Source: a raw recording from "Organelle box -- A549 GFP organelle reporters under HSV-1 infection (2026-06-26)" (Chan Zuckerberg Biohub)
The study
Live A549 human lung adenocarcinoma cells, each well carrying one GFP-tagged organelle marker, are left uninfected or infected with mCherry-tagged herpes simplex virus 1 (HSV-1) at MOI 3 and imaged on a spinning-disk confocal.

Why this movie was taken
It is one of many fields in a collection of organelle reporters under infection. For this marker there are 32 infected fields (wells B1, C1) and 9 uninfected fields (well A1). This is an infected field, well C1. Top left: GFP-tagged NPM1, a nucleolus marker, as the archive's maximum projection, which may not span the whole cell depth. Top right: label-free phase, one plane. Bottom left: the virus's mCherry, which fills infected cells, one plane. Bottom right: Hoechst (DNA), one plane. 0.352 µm per pixel. Seven frames, at 0, 3, 6, 9, 12, 15 and 18 h after virus was added. Cells can move, divide or detach unseen between frames. Fluorescence is reduced in size, with gamma 0.7 and fixed contrast; the brightest parts can saturate. There is no bleaching, drift or focus correction. Fields of one well may overlap and are not independent replicates. The field was not chosen for what it shows.

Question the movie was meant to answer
Do the NPM1 signal, DNA staining, cell appearance and viral mCherry change over 18 h after HSV-1 is added, and if so when and in which cells?

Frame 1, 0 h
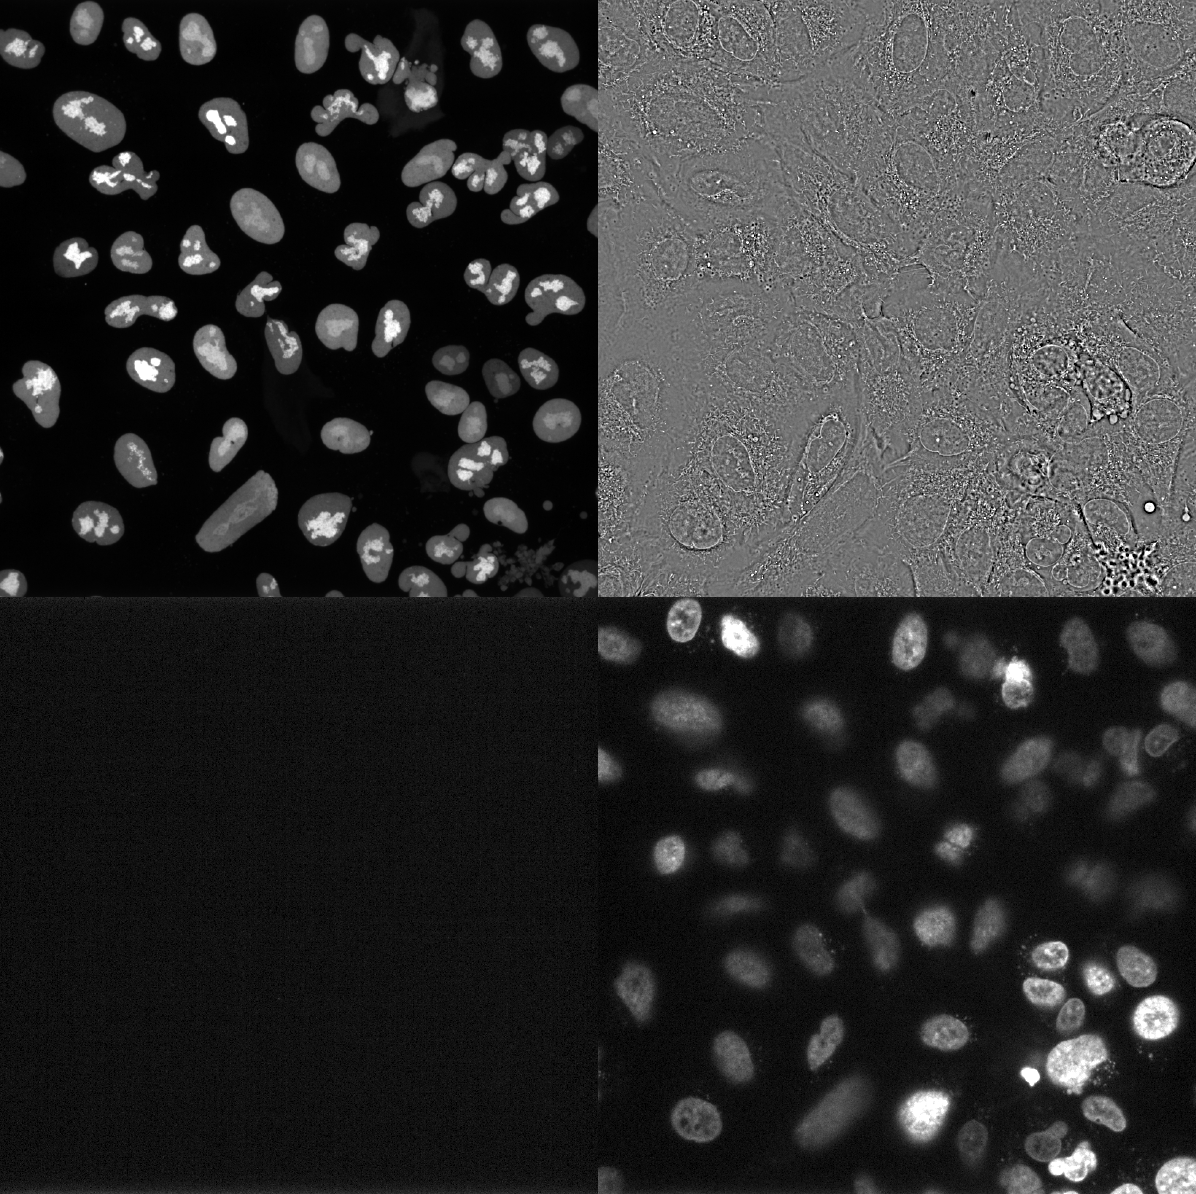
These A549 cells assemble ribosomes in nucleoli, condensates that form around active rDNA. NPM1 makes up much of their outer granular layer, where it helps ribosomal subunits mature, but it also exchanges continuously with the nucleoplasm, so its distribution reports nucleolar organisation. HSV-1 delivers its genome into this same nucleus, and in other work its replication compartments enlarge there, push host chromatin to the rim and disturb nucleoli. The experiment asks whether NPM1 leaves its condensates as the virus takes over, with mCherry showing which cells express viral genes.

At 0 h infection has not become visible: no cell has mCherry above background, as expected before the virus has had time to express its genes. Most nuclei hold NPM1 in bright, irregular, often fused nucleoli over a dimmer nucleoplasmic pool. The population already varies, however. Some nuclei, including a large elongated one, show only weak nucleolar contrast, and many others are lobed or carry small side buds, so neither trait can later be credited to the virus by itself. Most cells are flat and spread in a near-continuous monolayer, while a few are rounded or have compact, intensely Hoechst-stained DNA, probably dying or, in some cases, dividing. This stress also predates viral expression.

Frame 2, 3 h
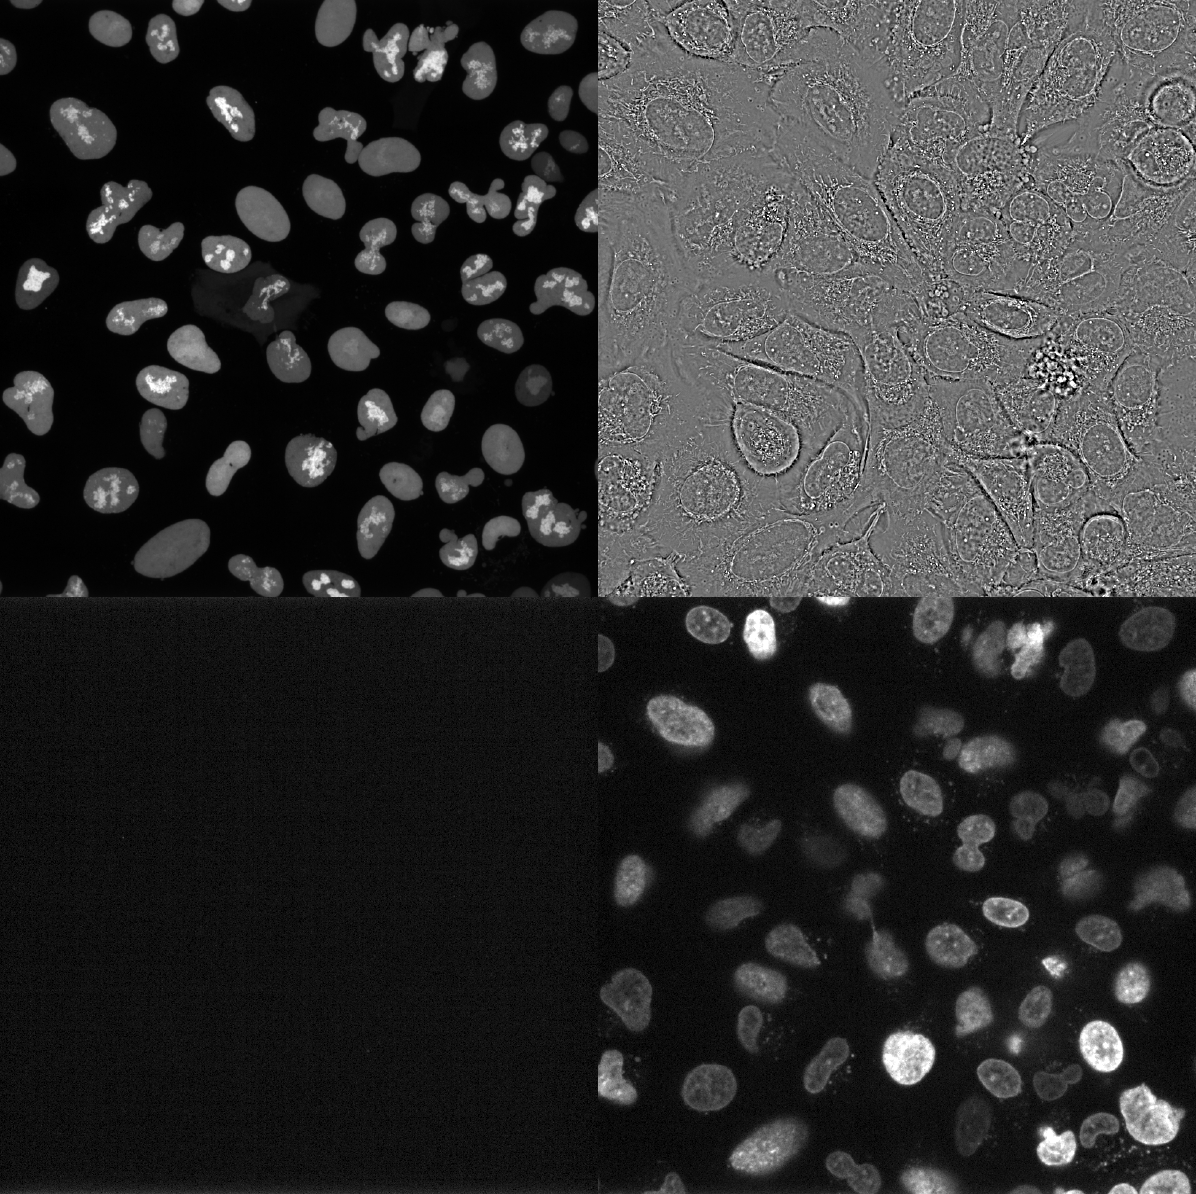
NPM1 is becoming less concentrated in nucleoli across much of the population, before any cell shows mCherry above background. In nuclei that began with weak contrast, including the large oval one in the upper middle, NPM1 is now almost even through the nucleoplasm. Several strongly marked nucleoli have become dimmer, thinner and more granular, as in the elongated, waisted nucleus at left. A few nuclei still hold compact, bright condensates, so the response is uneven.

The typical ratio of nucleolar to nucleoplasmic NPM1 falls by about a fifth, whereas it falls by less than a tenth in two uninfected fields over the same 3 h. Imaging or Hoechst alone therefore explains it poorly. An early effect of the virus or inoculum is likelier, although the infected wells are also more crowded. Typical nuclear NPM1 also dims by about a fifth without the nucleoplasm brightening, which simple redistribution does not explain. Weaker granular-layer binding is probably accompanied by some loss of signal, though a projection cannot measure total protein.

Hoechst shows no consistent rim of displaced chromatin, although its focus differs between the frames. Most cells remain spread, so general cytopathic rounding has not begun.

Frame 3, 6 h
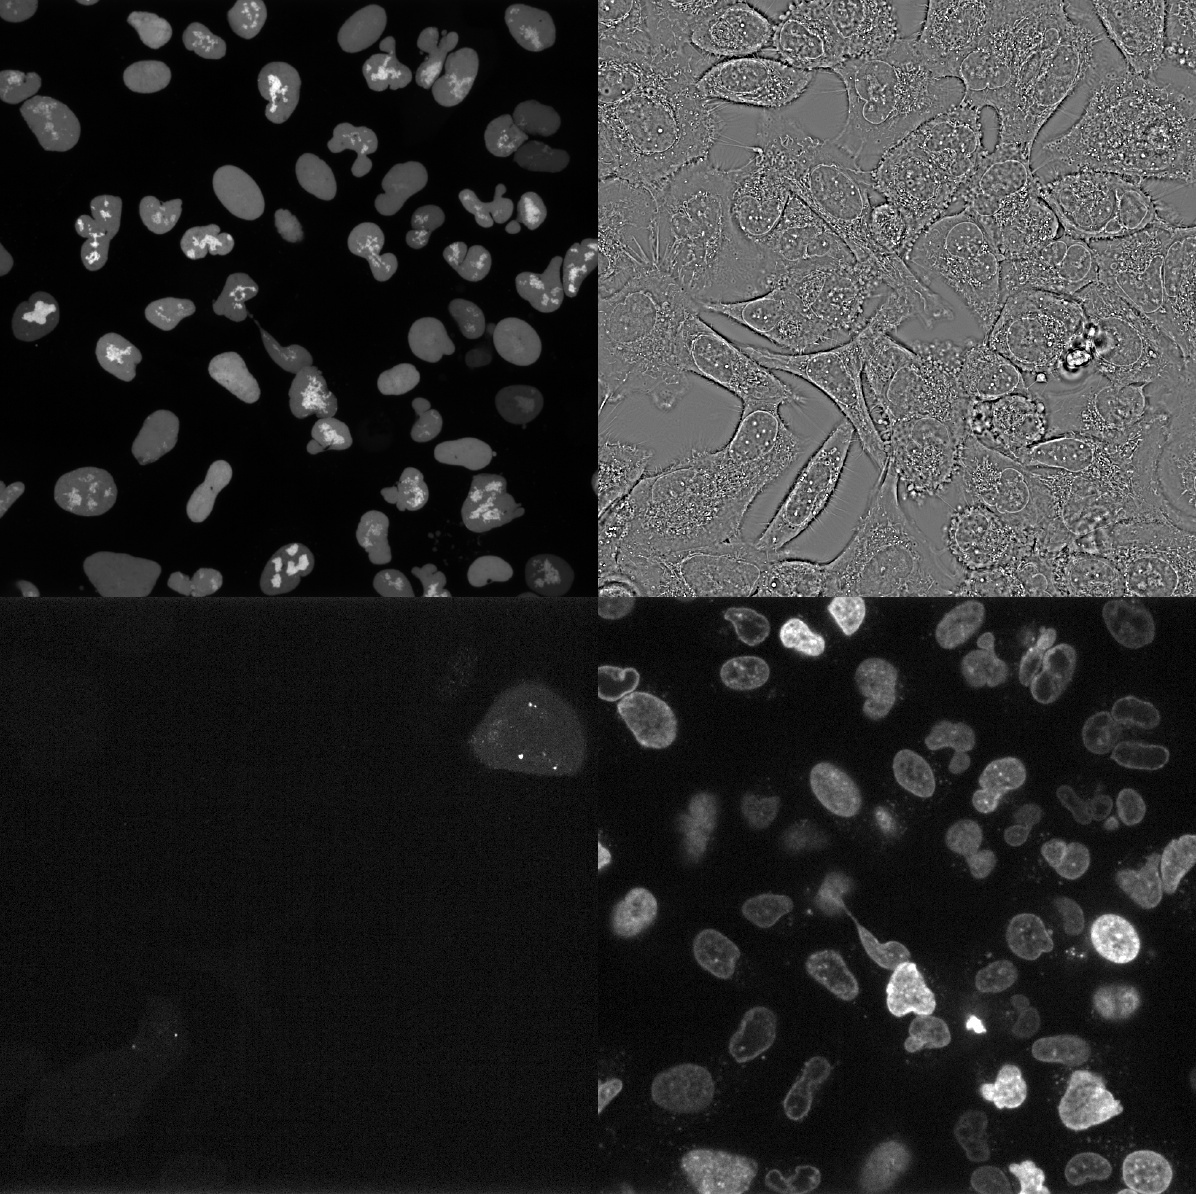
HSV-1 gene expression now reaches mCherry detection, first in one large, spread cell at upper right, which already has bright foci. It is much fainter in a lower-left cell and barely visible in a few others. In other work, onset differed between cells by more than 3 h even at MOI 5 (PMC5671993). The bright cell appears multinucleate. At 3 h its two dim nuclei seem to lie within a sharply outlined rounded cell, with a brighter, nucleolus-bearing nucleus just outside. Fusion is therefore possible, as is a rounded cell spreading over its neighbour. The two dim nuclei now have nearly even NPM1, while the third keeps thin nucleolar remnants.

Host chromatin now forms a thin Hoechst rim around a darker interior in several nuclei, including nuclei of this cell and others lacking detectable mCherry. Viral replication compartments probably displace it, with the reporter lagging. Uninfected fields show almost no such rims, including frames of similar focus quality.

Rim formation and NPM1 dispersal are not locked together: some rimmed nuclei have even NPM1, but one at upper right still holds bright nucleoli.

Cells have also retracted, opening gaps over about 4% of the field and drawing some into spindles. Uninfected fields open no new gaps over this interval, so weakened adhesion probably accompanies infection.

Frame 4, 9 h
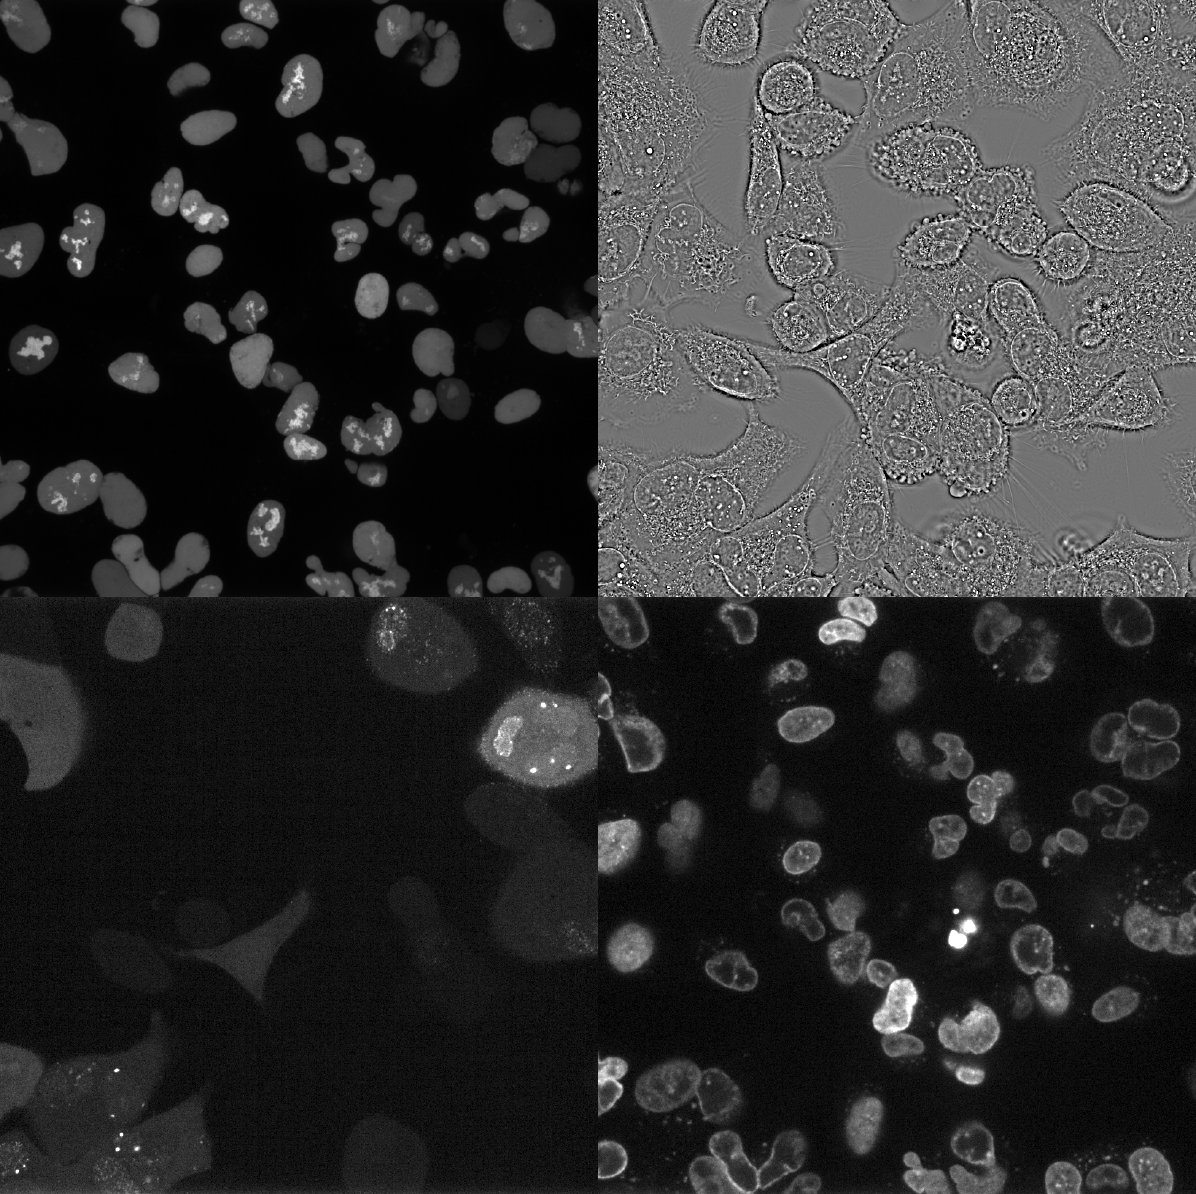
HSV-1 gene expression is now detectable in many more cells, covering nearly half of the nuclei, while the brightest cell at upper right has intensified. Staggered timing fits uneven viral dose and cell state. The field's link between infection and NPM1 is now clearer. The mCherry-positive triangular cell near the centre and several at lower left have even NPM1, and chromatin rims mark some positive nuclei at left. The strongest condensates mostly persist in mCherry-negative cells whose Hoechst remains evenly filled: the nucleolar ratio is typically about 1.3 in positive nuclei and 2.3 in negative ones.

Neither link is absolute: one lower-left nucleus keeps nucleoli within an mCherry-positive area, and some negative nuclei lack them. In several cells, granular mCherry now matches the outline of a nucleus or part of one. Some of these nuclei keep NPM1 remnants, as in the bright multinucleate cell, but others at lower left have even NPM1. Viral product is probably accumulating inside these nuclei, at different NPM1 stages, though one plane cannot prove it.

Retraction has widened the gaps to about 13% of the field, and more cells are compact and rounded. Uninfected fields instead keep closing their gaps, so even the mCherry-negative rounding may be early infection. Very bright, fragmented DNA beside a shrunken cell body probably marks a death.

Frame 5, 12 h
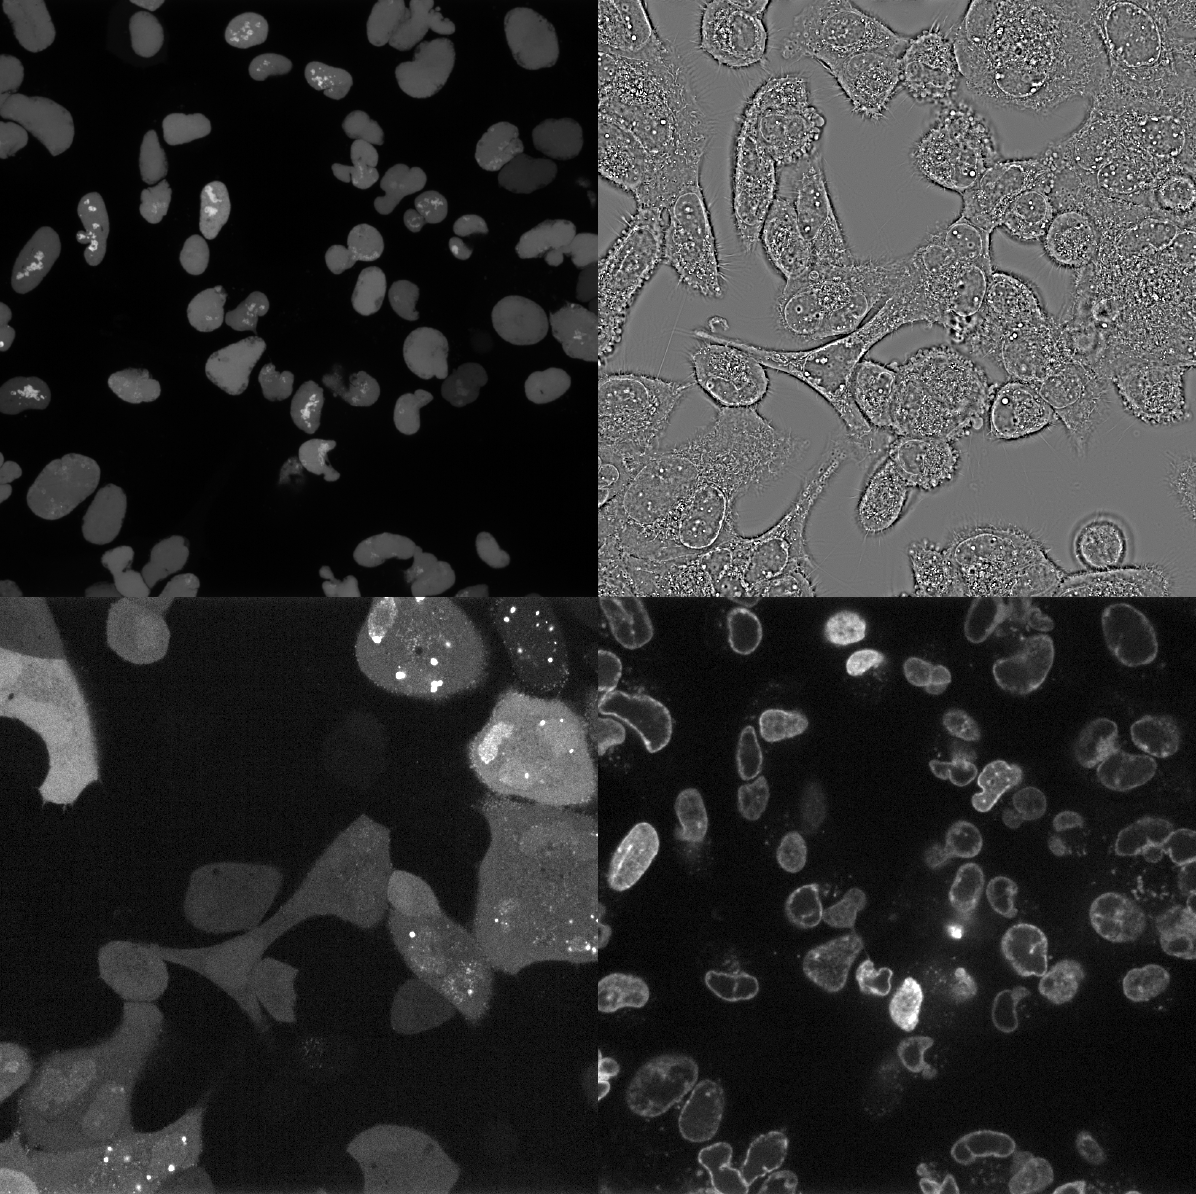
Infection now dominates the field, and nuclear reorganisation has advanced with it. Many more cells express mCherry, including the large cells at right and the spread cells at upper left, which have brightened strongly. NPM1 is nearly even in about half of the nuclei and reduced to small remnants in many others. The large lower-left nucleus that kept nucleoli within an mCherry-positive area now has only small specks, so its earlier exception looks like a delay.

Most NPM1 remains nuclear, favouring loss of granular-layer binding over general export. Two mCherry-positive cells are exceptions: a rounded cell at upper left and the multinucleate cell at lower left now have a faint NPM1 haze in their cell bodies, the first sign of weakened nuclear retention.

Hoechst rims around dark interiors are now widespread, consistent with expanding replication compartments. The clearest remaining condensates, such as those in the elongated nucleus at left, are mostly in mCherry-negative cells with filled Hoechst, strengthening the link without proving cause.

More positive cells now carry large, bright mCherry foci, probably tagged viral product concentrating at assembly sites or in aggregates. A granular patch again overlaps the NPM1-retaining nucleus of the multinucleate cell at upper right. Gaps have widened to nearly a fifth of the field, and a newly rounded cell at lower right is already faintly mCherry-positive, so its rounding may belong to infection.

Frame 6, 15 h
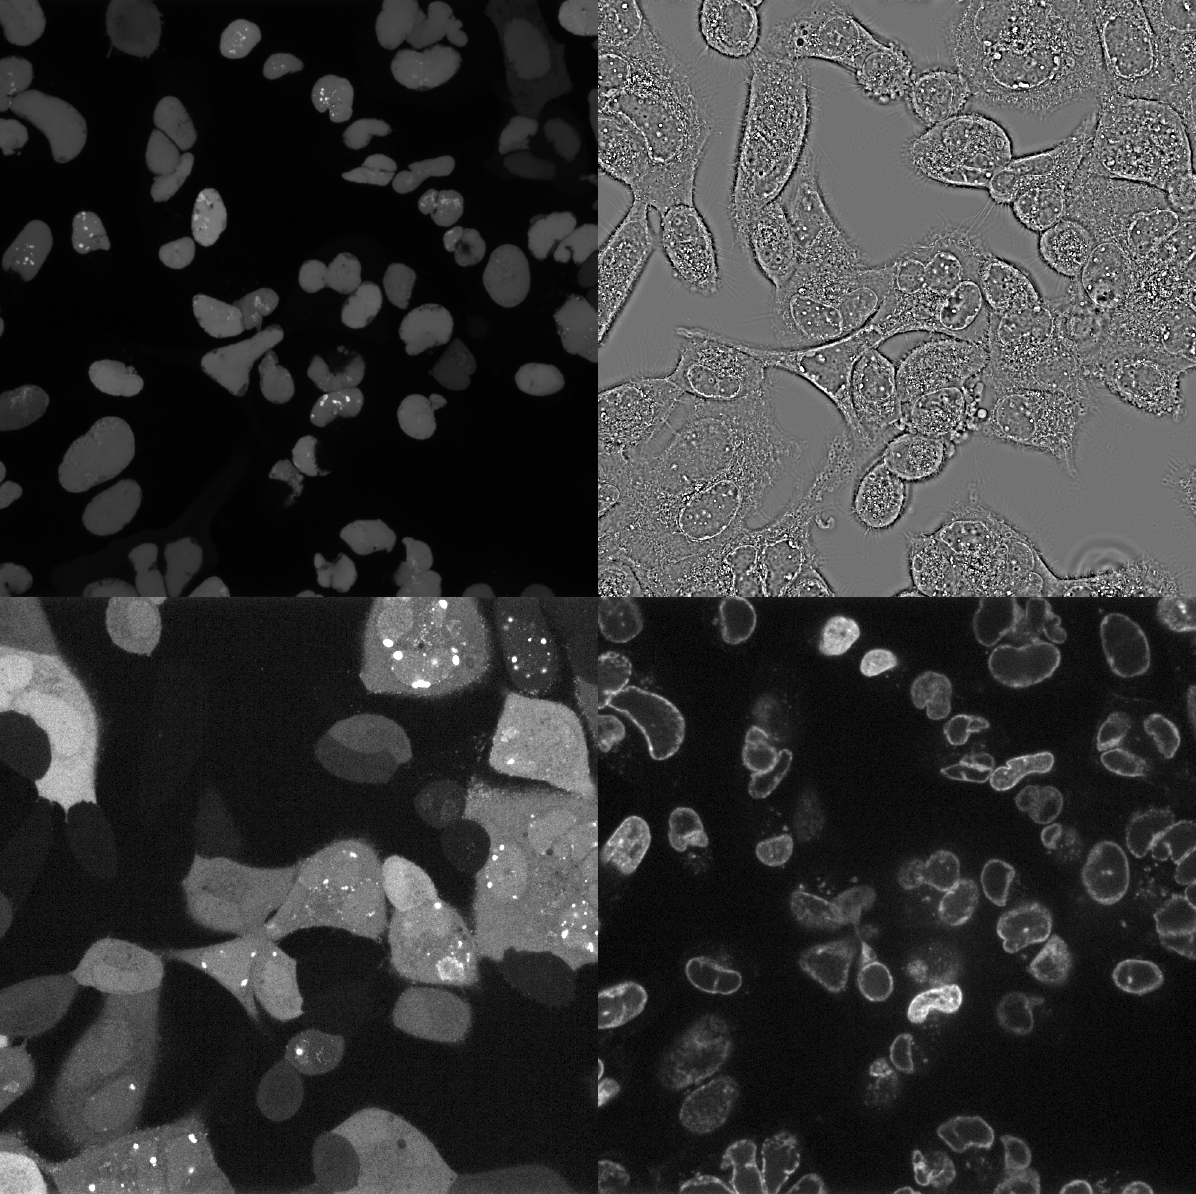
Infection is now reaching the hold-outs, and their nucleoli are dissolving as it does. The elongated left nucleus and its neighbours, which held clear condensates at 12 h, retain only small NPM1 specks as their cells gain faint mCherry. The elongated nucleus still has filled Hoechst, so granular-layer loss can precede a visible chromatin rim. The better-preserved specks are mostly in nuclei with bright, filled Hoechst and no detectable mCherry, but these have dimmed too. Uninfected fields keep their nucleoli throughout this interval, so infection below reporter detection is the likelier reason.

NPM1 escape has strengthened and spread. In the rounded cell at upper left, the nucleus has lost contrast as NPM1 fills the cell body; a foci-bearing cell at upper right shows the same. Weaker haze surrounds the nuclei of the multinucleate cells at upper right and lower left, a foci-bearing central cell and the processes of the triangular cell beside it. These mCherry-positive cells keep Hoechst-defined nuclei, many with rims, so the nuclear barrier is probably leaky rather than dismantled, although altered transport could also do this. In other work HSV-1 impairs nuclear pores (PMC6584977).

More central cells have gained mCherry foci, suggesting later-stage accumulation of tagged product. The upper-right multinucleate cell's granular patch has largely gone, through dispersal or a focus change. Gaps have stopped widening.

